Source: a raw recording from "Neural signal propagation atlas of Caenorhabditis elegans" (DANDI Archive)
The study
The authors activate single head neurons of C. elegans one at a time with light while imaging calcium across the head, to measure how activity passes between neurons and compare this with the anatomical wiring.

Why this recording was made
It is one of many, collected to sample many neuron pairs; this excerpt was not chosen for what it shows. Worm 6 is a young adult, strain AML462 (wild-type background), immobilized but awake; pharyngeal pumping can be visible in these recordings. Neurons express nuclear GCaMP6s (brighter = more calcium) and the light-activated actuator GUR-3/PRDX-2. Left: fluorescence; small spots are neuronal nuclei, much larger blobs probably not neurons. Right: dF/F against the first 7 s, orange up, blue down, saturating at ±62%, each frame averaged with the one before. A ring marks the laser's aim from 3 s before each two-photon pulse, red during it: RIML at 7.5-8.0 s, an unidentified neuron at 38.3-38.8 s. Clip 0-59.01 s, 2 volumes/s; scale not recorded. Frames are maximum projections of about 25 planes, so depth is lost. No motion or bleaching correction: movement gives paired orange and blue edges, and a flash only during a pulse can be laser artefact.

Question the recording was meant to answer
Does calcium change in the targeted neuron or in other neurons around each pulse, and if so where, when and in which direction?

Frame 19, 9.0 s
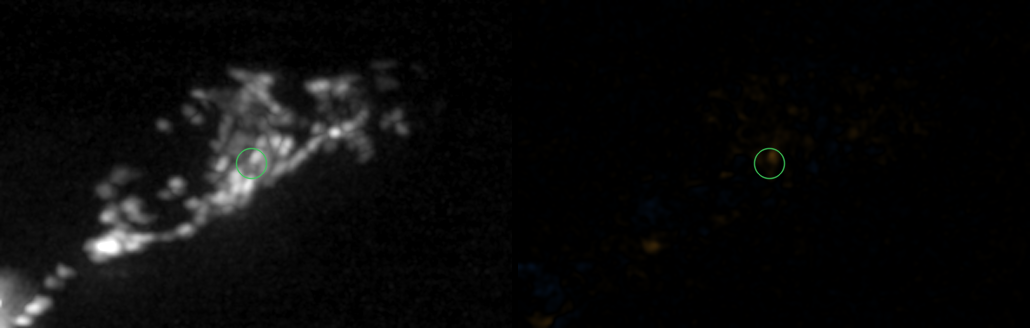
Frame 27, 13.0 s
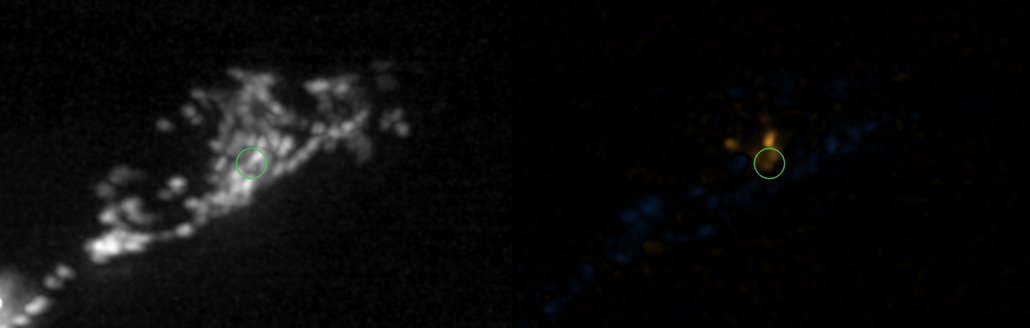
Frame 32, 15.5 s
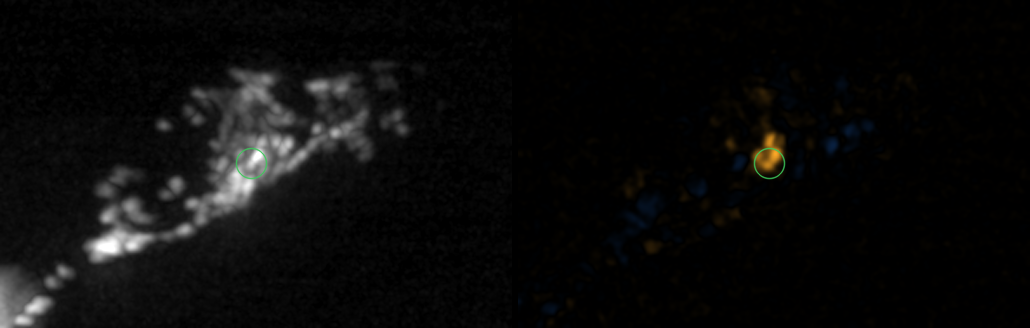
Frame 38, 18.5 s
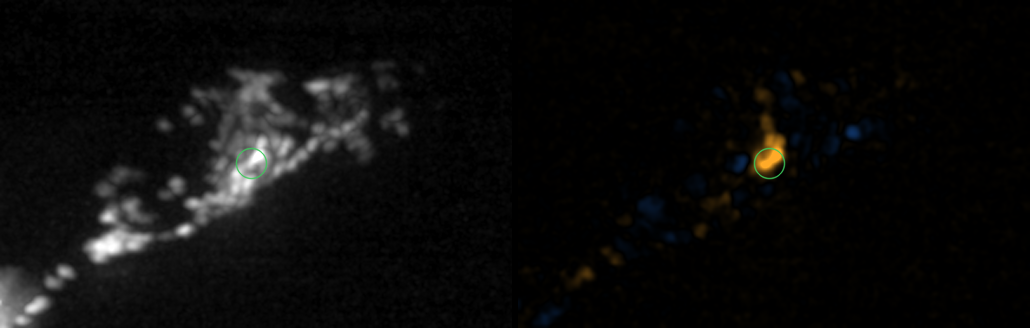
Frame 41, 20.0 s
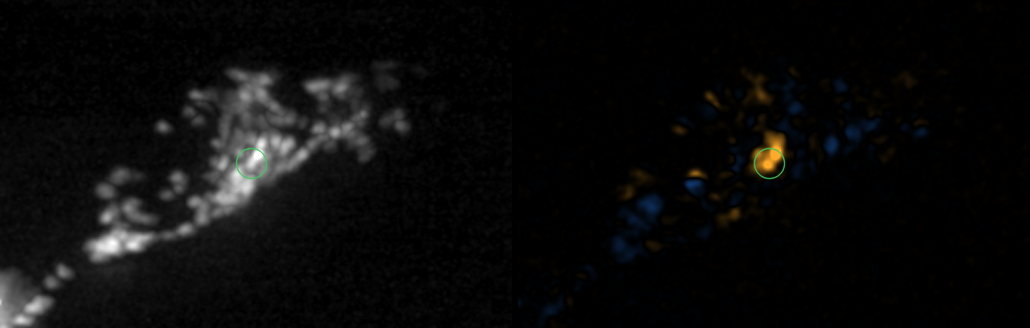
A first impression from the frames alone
A dorsal neighbour rises before the stimulated neuron's own nucleus and clears long before it. Frames: the dorsal nucleus climbs from about 9.5-10.5 s and nearly doubles by 13 s, when the aim's centre is up only about 35%. It fades by 25 s while the target stays near double. A follower that leads its driver and also quits first is odd for simple one-way propagation. Established: nuclear GCaMP6s lags membrane events, and GUR-3/PRDX-2 is present in many neurons. Inference: the dorsal cell may be a tightly coupled partner with faster nuclear calcium, a neighbour hit directly by light, or the true RIML with the aim slightly off. Each reading changes which cell is the source in the propagation measurement.

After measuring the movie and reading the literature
Dim neighbour brightens before the aim spot
In one trial, after a light pulse aimed at one worm neuron, a dim spot just above it brightened about 3 seconds before the spot at the aim point and faded sooner, but this flattened movie cannot show which spot was the stimulated cell or whether its late rise was real.

The tests that would decide this could not be run: no depth planes, no cell identities, and no second RIML pulse in 5 other movies. What follows is one trial.

After the pulse at 7.5 s a cluster of nuclei brightens in turn. The first reader's order is in the pixels. With motion under half a pixel, the dim dorsal spot D1 passes +35% at about 10.5 s and the aim-centre spot C at 13.75 s, in 12 of 12 region variants. D1's fitted half-decay is 18.5 s and C's 42 s. Such a step is rare: 4 of 63 spots in the clip, and D1 alone at that time. The later dorsal signal, however, belongs to a second spot, D2.

What it means is open. The ring holds two candidates. B, 9-10 px from the centre, shows a small early rise that 0 of 58 distant nuclei match. If B is the target, it may have responded first. Several measurements count against that. B's main rise comes later than D1's (half-rise 13.75 against 10.75 s) and the two share a sustained onset of 10.25 s in the joint fit. B is already slightly up in the frame before the visible flash and D1 is itself slightly raised by 8.5-10 s. A spot 41 px away crosses half a second before B.

C's lateness may be partly made by the processing. Each frame is a maximum projection, and C has no baseline peak of its own, so a dim nucleus there could be hidden until it outshines the shoulder of B. This is possible but fragile: only 6 of 54 simulated rises reproduce C's timing, and 2 of 18 at C's own end level. The smoothing and pair averaging blur times by about half a second, too little to make a 3 s gap. The excerpt gives 7 s of baseline, too short for sham pulses.

Direct light on D1 is unlikely. The one-frame flash lies within about 4 px of the ring centre in 7 of 10 pulses, and D1 shows none. The paper reports cell-sized excitation. RIM's gap junctions with AIB, AVA and AVE make a coupled follower plausible but nothing here tests it.

Across movies, a spot 13-50 px away crosses before the first aim response in 3 of 8 pulses with an aim response. In two of these, far spots do so too.

The source paper, the nearest work opened, reports variable downstream shape and measures in 3D; the text read does not discuss this case. I lean to a projection and assignment effect (about 45%) over a real early follower (about 38%).

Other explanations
(a) Real early follower, with the stimulated cell's nuclear calcium rising late or in two steps (about 38%). For: D1's step is 1 of 63 at that time, order holds in 12 of 12 ROI variants, both B and C have half-rise later than D1, W also rises early; RIM has gap junctions with AIB, AVA, AVE. Against: one trial, no identities, masking not excluded. (b) D1 hit directly by the light (about 10%). For: about 23 px away, depth unknown. Against: outside the ring, -0.3 counts in the flash frame, onset over 2 s after the pulse; one-frame flashes lie within about 4 px of the ring centre in 7 of 10 pulses; paper reports cell-sized excitation. (c) Spontaneous D1 event (about 5%). Against: step events are rare, 4 of 63 spots in 59 s; cannot be excluded from one trial. (d) One nucleus split, or movement (about 2%). Against: shifts <0.5 px, separate peaks and time courses.

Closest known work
Nearest, opened: PMC10632145, the source. Same: evoked responses in target and others with variable kinetics. Left as new: only the description of this one trial, a neighbour's visible response starting before and ending before that at the aim centre. PMC8570696 (opened): RIM gap junctions with AIB, AVA, AVE; makes coupling plausible, has no such timing. PMC11228852 (opened in part): TWISP strain and GUR-3/PRDX-2 mechanism; does not address it. Searches found nothing closer.

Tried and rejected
Earlier verdict 'artefact' at 65%: withdrawn after a check (masking fits only 6 of 54 simulated rises) and on rereading a check (B's half-rise is later than D1's). First chance test sampled starts every 4 s and missed D1 (nearest picked peak 9.5 px away); replaced by a check. Unconstrained NMF merged D1 with B and ring residue, so not used for timing. Sweep-to-sweep alternation handled by parity normalisation and pair averaging. Ring inpainting as the source of B's early rise: it persists with ring-free and ring-only baselines and smaller ROIs.

